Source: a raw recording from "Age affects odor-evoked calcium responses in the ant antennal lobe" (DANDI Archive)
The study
The authors image odour responses in the antennal lobe of living clonal raider ants (Ooceraea biroi) and ask whether odour coding differs between young, nurse-like ants (about two weeks) and older, forager-like ants (about two months). Stimuli are five general odorants, two alarm pheromones or paraffin oil solvent.

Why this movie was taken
It is one trial of that collection, not chosen for what it shows. A 20-day-old worker (young group) gets 48% 4-methyl-3-heptanone, an alarm pheromone, triggered from 2.4 to 7.4 s. GCaMP6s in Orco-positive olfactory sensory neurons reports calcium in their axons in the glomeruli. Two-photon, right antennal lobe; up lateral, right anterior, though the picture may be rotated or mirrored. Top row: mean of 4 planes 25-70 µm deep; bottom: 85-130 µm. Left: fluorescence, contrast set per row. Right: dF/F against the first 3 volumes (dark grey none, brighter a rise, black a fall), smoothed. 40 volumes, 1.21 s apart, 0-47.18 s; 0.385 µm per pixel. Only 8 of 33 planes are used, so some glomeruli are missed. Planes are aligned in x and y only: depth shifts can give flicker or mottling, and bleaching slow dimming.

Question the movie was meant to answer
Does calcium change in the antennal lobe around the odour, and if so where, when and for how long?

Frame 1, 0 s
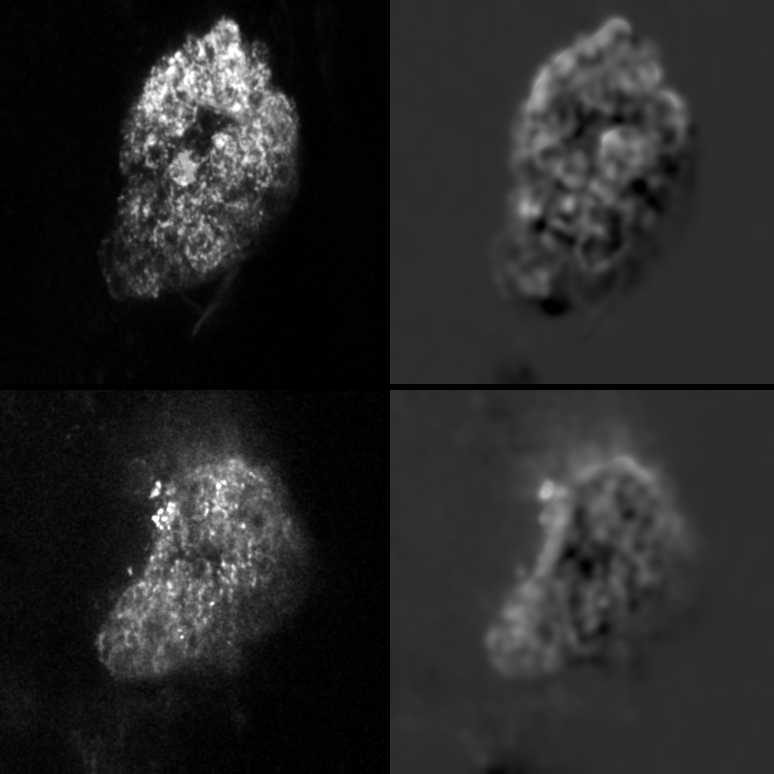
Olfactory sensory neurons in the ant's antenna send their axons into the antennal lobe, where, as known from other work, axons from neurons with the same receptor generally converge on one glomerulus. There they synapse onto projection neurons and local interneurons. Odorants open receptor channels containing Orco, spikes travel down the axons, and calcium enters the terminals to drive transmitter release; GCaMP6s reports that entry. Because only the sensory axons carry the sensor, any signal here is the lobe's input, not its output. The experiment asks which glomeruli 4-methyl-3-heptanone recruits; in earlier work on this species, alarm pheromones activated only a few.

No odour has been triggered yet, so the lobe is at rest. Resting fluorescence already reveals densely packed, granular axon terminals, with a few rounded glomeruli visible in the shallower planes around a dark core that probably holds few sensory terminals. The deeper planes are more diffuse, with intense puncta along one edge whose identity is unclear. The dF/F mottling, rises along the lobe's margins and in the deep lobule and adjoining strip, and neighbouring falls, is scattered and edge-hugging. Since this volume belongs to its own baseline, small tissue shifts explain it better than odour-driven calcium, though spontaneous activity cannot be excluded.

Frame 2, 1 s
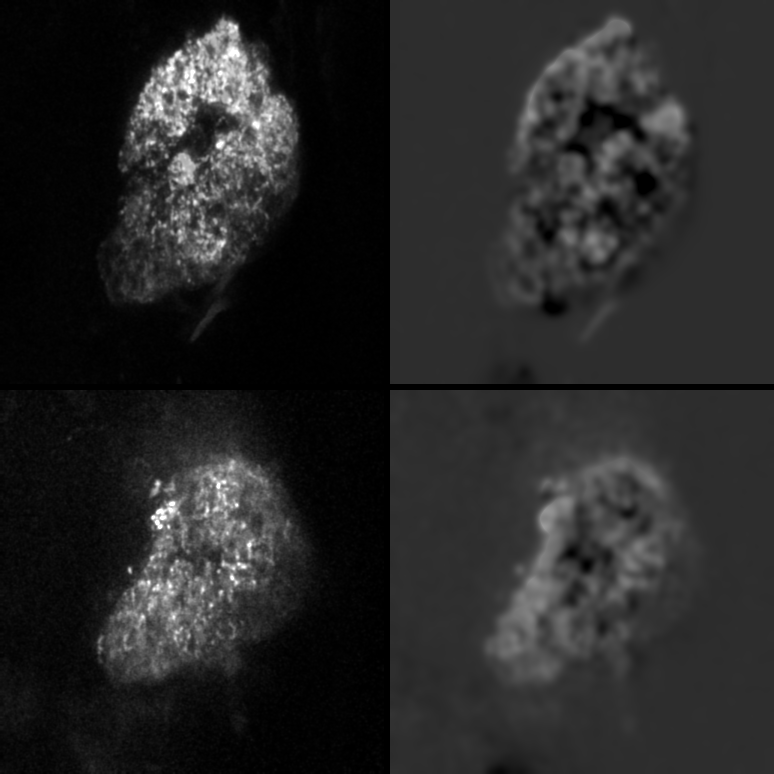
The sensory axons are still at rest: the alarm pheromone has not been triggered, and the lobe shows no calcium rise that holds to one glomerulus across both volumes. In the shallower planes, the raised patch beside the dark core has shrunk while another has appeared on the lobe's margin. The core itself looks wider, a rounded glomerulus farther down has lost its clear outline, and a fine process just outside the lobe is more distinct. Structure and brightness changing together suggests that the brain moved slightly in depth, probably through breathing, haemolymph pumping or muscle activity, bringing different terminals into the sampled planes. Brief spontaneous firing could still contribute to the marginal patch.

The deep strip and lobule stay above baseline in both volumes. Because the baseline averages three volumes, the next must be dimmer there, so this persistence is not evidence of sustained input. A real odour response should exceed this mottling and stay within a glomerulus.

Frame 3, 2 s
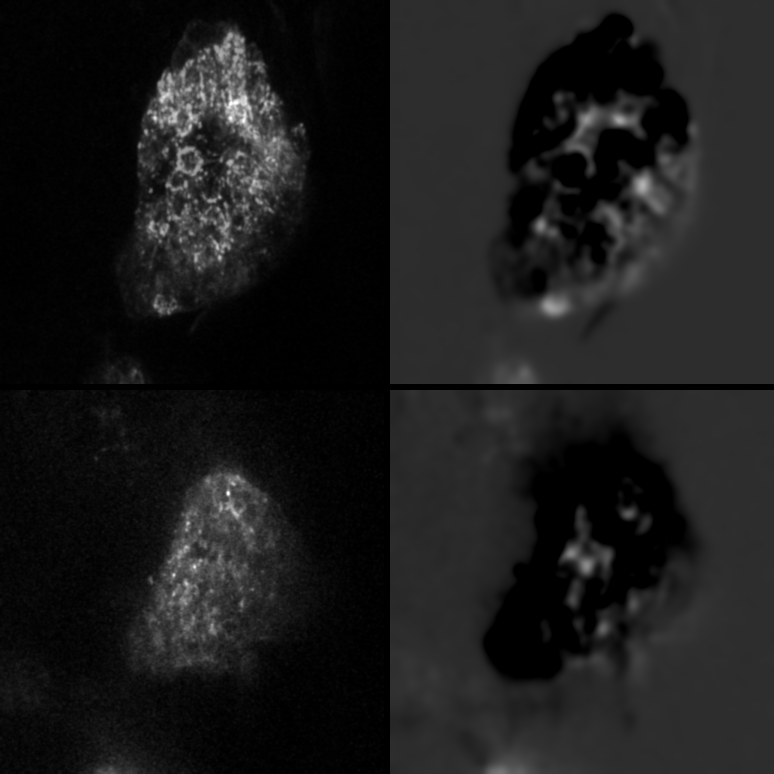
The brain has probably moved abruptly in depth, so a different slice of the lobe is being sampled; the sensory axons have not lost calcium everywhere. The lobe's outline shifts and narrows, the deep puncta and strip disappear, and new structures appear beyond the lobe. dF/F falls across most of the lobe, with rises where the new slice brings in terminals. Muscle contraction or haemolymph pumping could cause this. It coincides with the odour trigger, but one volume cannot show whether the ant reacted to the stimulus or moved by chance.

The new slice is informative about wiring: a glomerulus that looked like a filled disc now appears as a ring, as if cut through its middle rather than its cap. Its sensory terminals probably line the rim around a terminal-poor core, as in other Hymenoptera.

Because this displaced volume is a third of the baseline, later dF/F will carry its imprint, and it probably explains the deep strip's earlier apparent elevation.

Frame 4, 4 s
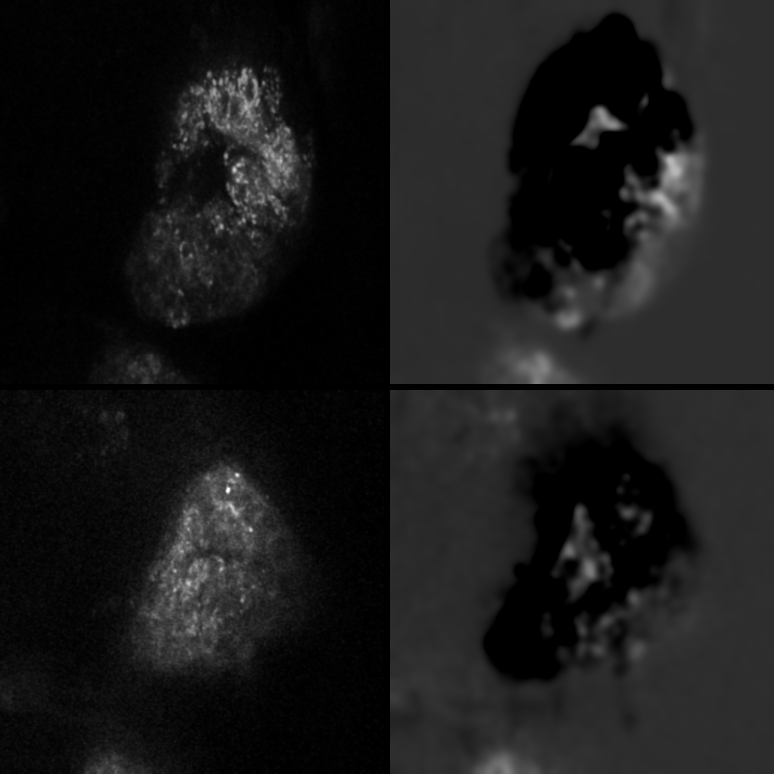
The brain has shifted further in depth now that the odour has been triggered, and this movement masks most of what the sensory axons might be doing. In the shallower planes the ring-shaped glomeruli are gone, the dark core has opened wide, and the lobe has shrunk at its lateral end toward the tapered outline of the deeper planes. This slice therefore probably lies deeper in the lobe. Two displaced volumes in a row point more to a sustained contraction or change of posture than a single brief twitch. An alarm reaction could produce that, but so could chance movement.

The axon terminals flanking the core show the clearest dF/F rise. However, their arrangement has changed too, and the small rise near the core's edge lies where terminals have moved into formerly dark tissue. Odour-evoked calcium may contribute, but no identifiable glomerulus brightens in place. The structure outside the lobe also brightens as more of it enters the planes, again favouring displacement.

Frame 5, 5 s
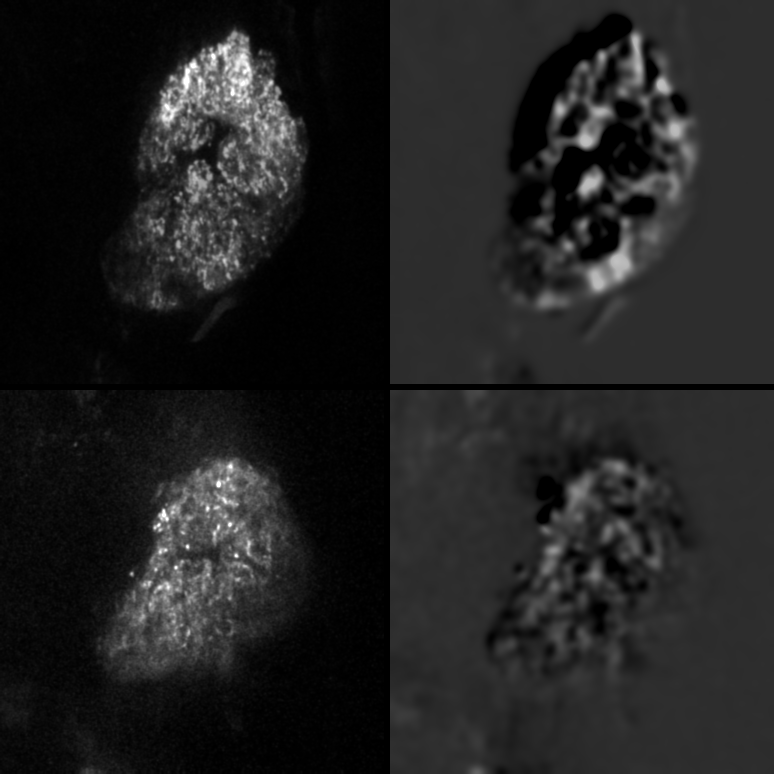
The brain has largely moved back toward its resting depth while the odour is still on. The shallower lobe regains its lateral end, the dark core narrows, the structure beyond the lobe disappears, and the fine process seen outside it at 1 s returns. Deep puncta also reappear along the edge. Fluorescence recovering this fast across the lobe confirms that most of the earlier fall was displacement, and points to a contraction lasting a few seconds rather than the lasting change of posture suggested at 4 s.

The return is incomplete: a crescent along the lateral-posterior margin is still below baseline. Elsewhere, rises and falls interlock, as expected if terminals are slightly misplaced relative to a baseline that itself includes a displaced volume. The best candidates for odour-driven input are the rounded cluster of terminals beside the core and a patch at the anterior-medial margin. Both are bright in the fluorescence as well, but only persistence in a stable brain would separate calcium from movement.

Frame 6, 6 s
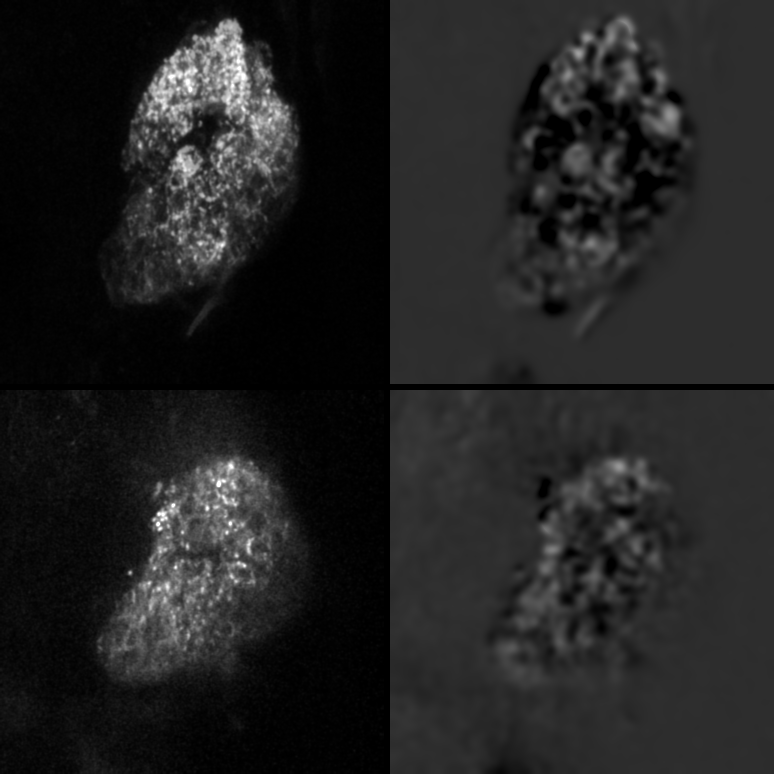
The brain has settled further toward its resting position while the odour is still on, so glomeruli can be compared with their resting state again. The below-baseline crescent along the lateral-posterior margin shrinks to a thin remnant, and the strongest rises elsewhere weaken, confirming that much of the earlier contrast was misplaced tissue.

The rounded glomerulus beside the core looks raised as a disc of about glomerular size, about 10 µm across, and a patch at the anterior margin looks raised too. Neither is convincing odour-driven calcium. Compared with 0 and 1 s, before the brain moved, the glomerulus is only about 3% brighter and the patch about 7%, so both have essentially regained their resting fluorescence. They look raised mainly because the displaced volume at 2 s lowers the baseline there. The anterior-medial patch fades and now looks mostly like displacement.

The deeper terminals show only weak, scattered rises, including in the lobule raised before the odour, which is probably the same baseline imprint. A small response elsewhere could still be hidden, because the tissue has not quite stopped moving.

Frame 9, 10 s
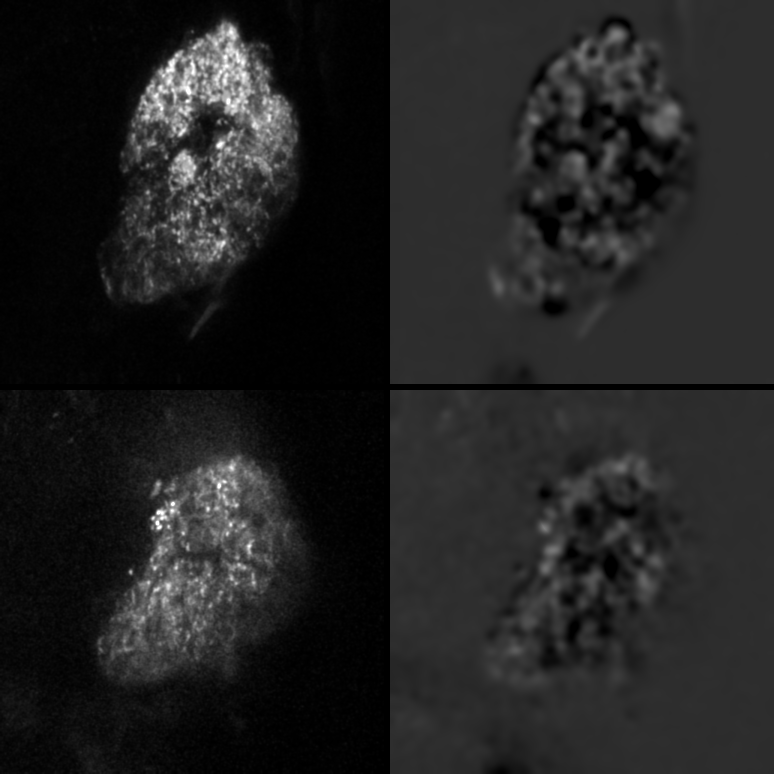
Sensory axons at the lobe's posterior-medial tip are probably responding to the odour. A thin band of terminals along that edge of the shallower planes, about 10 µm long, is near its resting level at 7 s, brighter at 8 s, and by 10 s about one and a half to two times as bright as at 0-1 s. The brain is now steady, and most of the lobe holds an unchanged pattern from 8 to 10 s, so a general shift explains this poorly. In a second trial of the same odour in this ant, without the opening displacement, a band in the same place brightens at nearly the same time. That favours calcium entering a few terminals, perhaps the shell of one glomerulus. The delay of some 4-6 s from the trigger could reflect slow odour arrival, weak drive or the early displacement. A slight depth drift remains possible, since the lateral tip gains a below-baseline rim.

The glomerulus beside the core and the anterior patch behave differently. Both keep a steady dF/F rise after the trigger ends at 7.4 s, yet neither is clearly brighter than it was at 0-1 s, so their apparent rise is an imprint of the displaced baseline volume.

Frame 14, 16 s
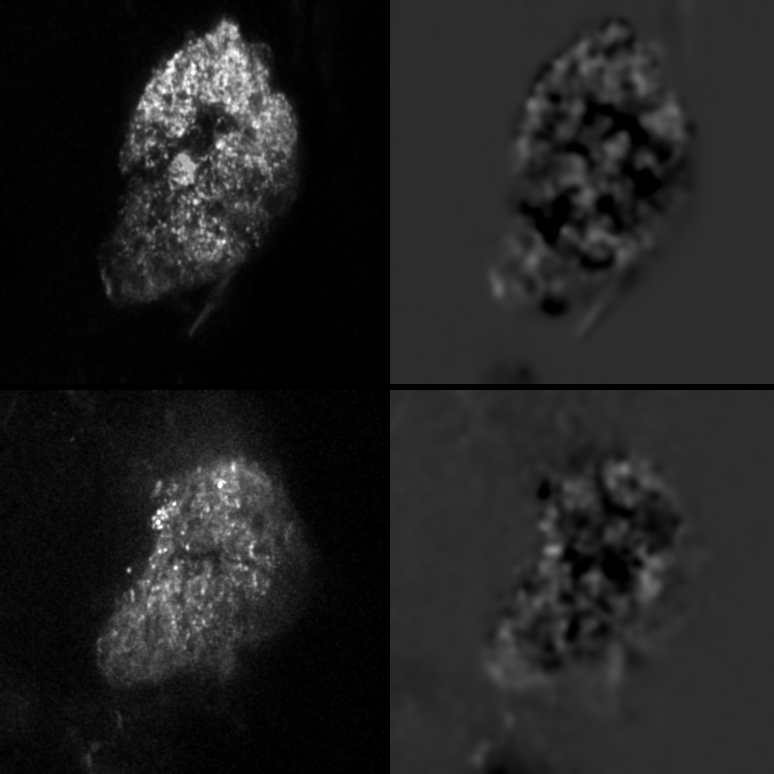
The terminals along the lobe's posterior-medial tip stay bright from 12 to 16 s, holding a plateau at roughly twice their resting level several seconds after the trigger ended. Lingering odour, slow receptor deactivation and GCaMP6s decay could each contribute to such a long signal. A second bright band appears beside the first in some volumes and is lost in others, so small depth movements change how much of this probable glomerulus is sampled.

Elsewhere the tissue drifts slightly in depth. By 15-16 s the deeper planes gain a fine process beyond the posterior-medial end and a faint strip at the medial edge, while the anterior margin falls below baseline. New structures appearing as others dim suggests muscle or tissue relaxation, perhaps with some bleaching.

The rise in the glomerulus beside the core breaks into a crescent, although its terminals stay bright as a filled disc, and the anterior patch fades somewhat. Both are now slightly dimmer than at 0-1 s, which again speaks against odour-driven calcium in them. The deep posterior-medial lobule looks raised in dF/F but is also no brighter than before the odour.

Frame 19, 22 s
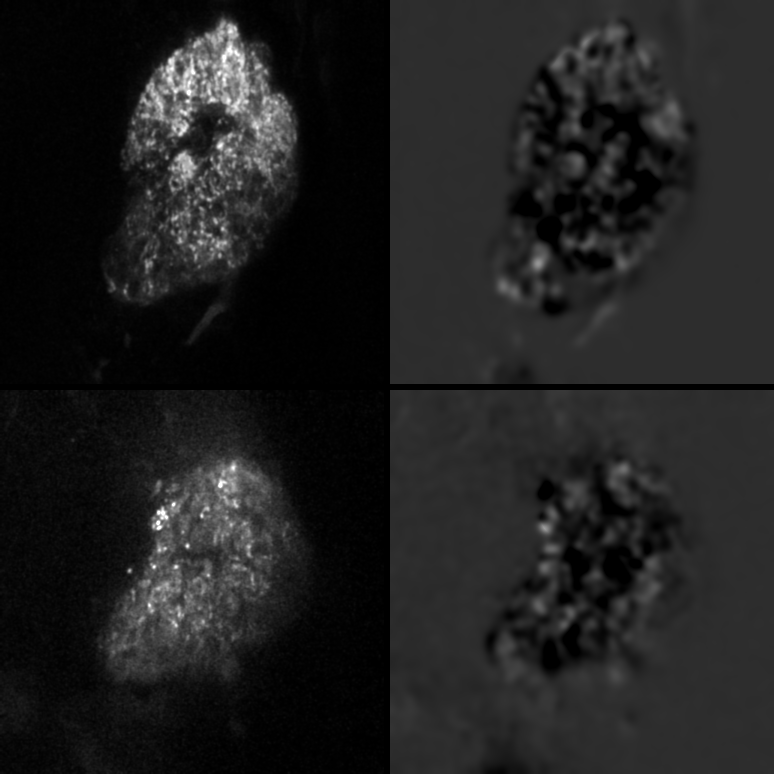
The posterior-medial terminals remain bright through 21 s, at about twice their resting level, while the brain rocks in depth instead of drifting one way. Their persistence is the only change that follows the odour; no new group of sensory axons joins in. At 22 s the band is displaced and splits as the whole slice shifts, so its apparent change then is movement.

The deep posterior-medial lobule loses its rise by 18 s, partly regains it at 19 s, then falls again. The fine process beyond it fades, returns and disappears almost in step. Calcium in one group of terminals would not make a separate structure come and go, so depth movement explains that lobule, probably through muscle activity or haemolymph pumping.

By 22 s the shallow planes have shifted too: the dark core widens, the process outside the lobe broadens, and the posterior margin falls below baseline. The glomerulus beside the core regains a disc-shaped rise although its terminals look no brighter and less sharply bounded, and the anterior patch remains, as expected of a displaced-baseline imprint.

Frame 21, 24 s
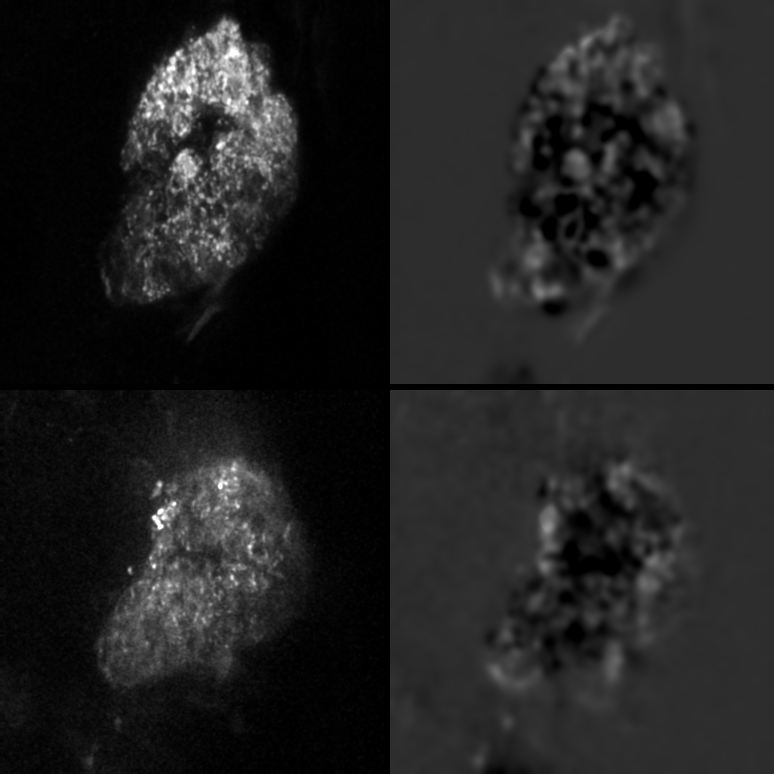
The brain swings in depth again, and no separate late response appears; the posterior-medial terminals are still well above rest but easing, from about twice their resting level toward one and a half times. The 22 and 23 s volumes nearly match; the jump comes by 24 s. Small structures beyond the lobe's posterior-medial end leave the shallow planes and appear at nearly the same place in the deep planes. This suggests that the tissue sank relative to the imaging planes, so each group now samples slightly more superficial tissue. The narrower dark core fits, as does the deep lobe's bulging posterior-medial end, whose rise is now a crescent along its new edge rather than a filled glomerulus.

The glomerulus beside the core becomes a sharper, brighter disc in this same step, as expected if it is cut nearer its cap. The anterior patch also rounds up, about 16 s after the trigger ended. Spontaneous firing could add calcium, but brightening that accompanies displacement is poor evidence for an odour response in either. Muscle activity or haemolymph pumping probably drives the swing.

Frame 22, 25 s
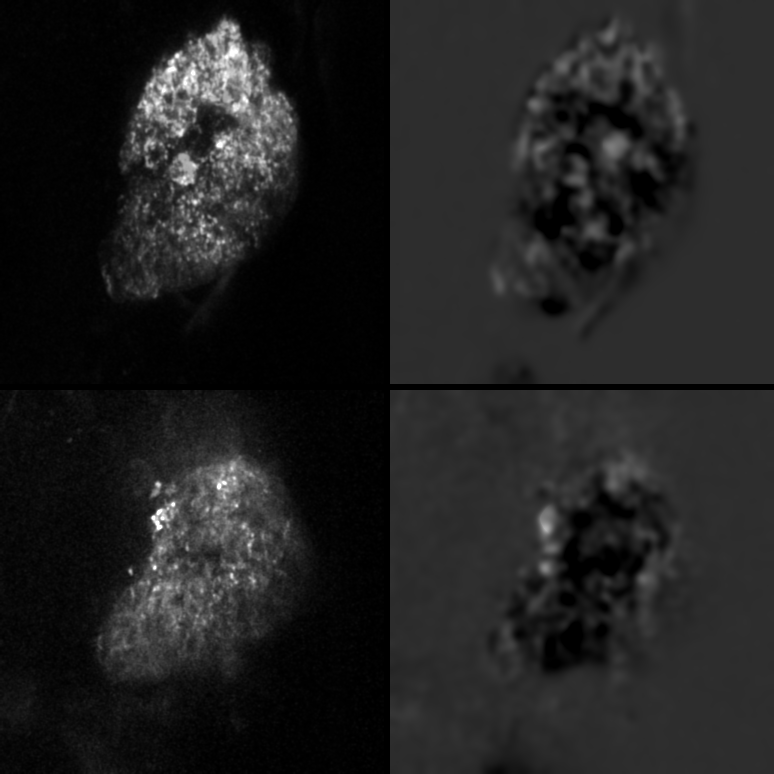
The brain moves in depth again, and no new group of sensory axons follows the odour about 18 s after the trigger ended; the posterior-medial terminals remain raised. The swing seen at 24 s partly reverses: the deep posterior-medial end loses its bulge and raised edge, small structures beyond it vanish, and the shallow core widens slightly. The fine process outside the lobe dims instead of broadening as it did at 22 s, so the brain is probably tilting or deforming, not retracing one path.

The glomerulus beside the core stays a bright disc, but its rise breaks up beneath a below-baseline cap, as expected if its terminals shifted medially. The anterior patch thins to a rim along the lobe's margin. Both changes fit movement, not a response ending.

A new rounded rise appears across the core, where a bright group of terminals was already present. It is still dimmer than at 0-1 s, so the rise is partly an imprint of the baseline. Spontaneous calcium is possible, but one volume during movement cannot establish it.

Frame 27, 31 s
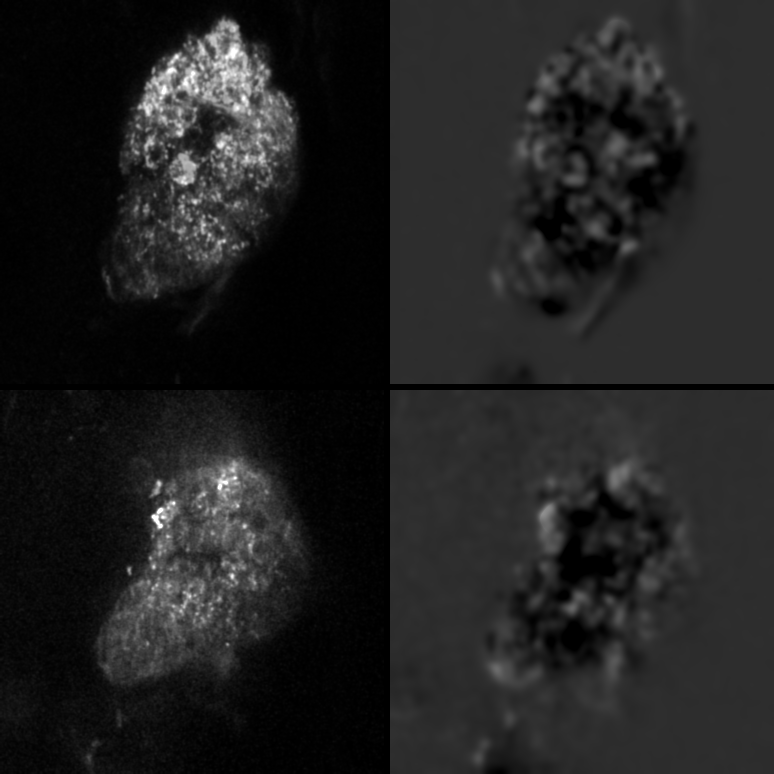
The odour-linked signal in the posterior-medial terminals is fading, and no delayed response appears in other sensory axons more than 20 s after the trigger ended. The band at the tip is still above rest but clearly weaker than at its plateau. Meanwhile the lobe is probably sinking again, this time over several seconds rather than in one jump. From 28 s, granular terminals emerge in the medial half of the deep lobe as a compact cluster. By 29 s the small structures beyond its posterior-medial end return, and by 31 s that end has a raised rim and a clearer dark cleft beside it. This repeats much of the 24 s state, supporting recurrent displacement that brings more superficial tissue into the deep planes, probably driven by muscle activity or haemolymph pumping. The process outside the shallow lobe brightens and dims between volumes, so faster motion is superimposed.

The rounded rise across the core persists through 29 s, then weakens and breaks up. Lasting several volumes makes brief spontaneous calcium slightly more plausible than it seemed at 25 s, but the concurrent movement leaves it unresolved. The glomerulus beside the core stays a bright disc with only a partial, crescent-shaped rise, again arguing against sustained input.

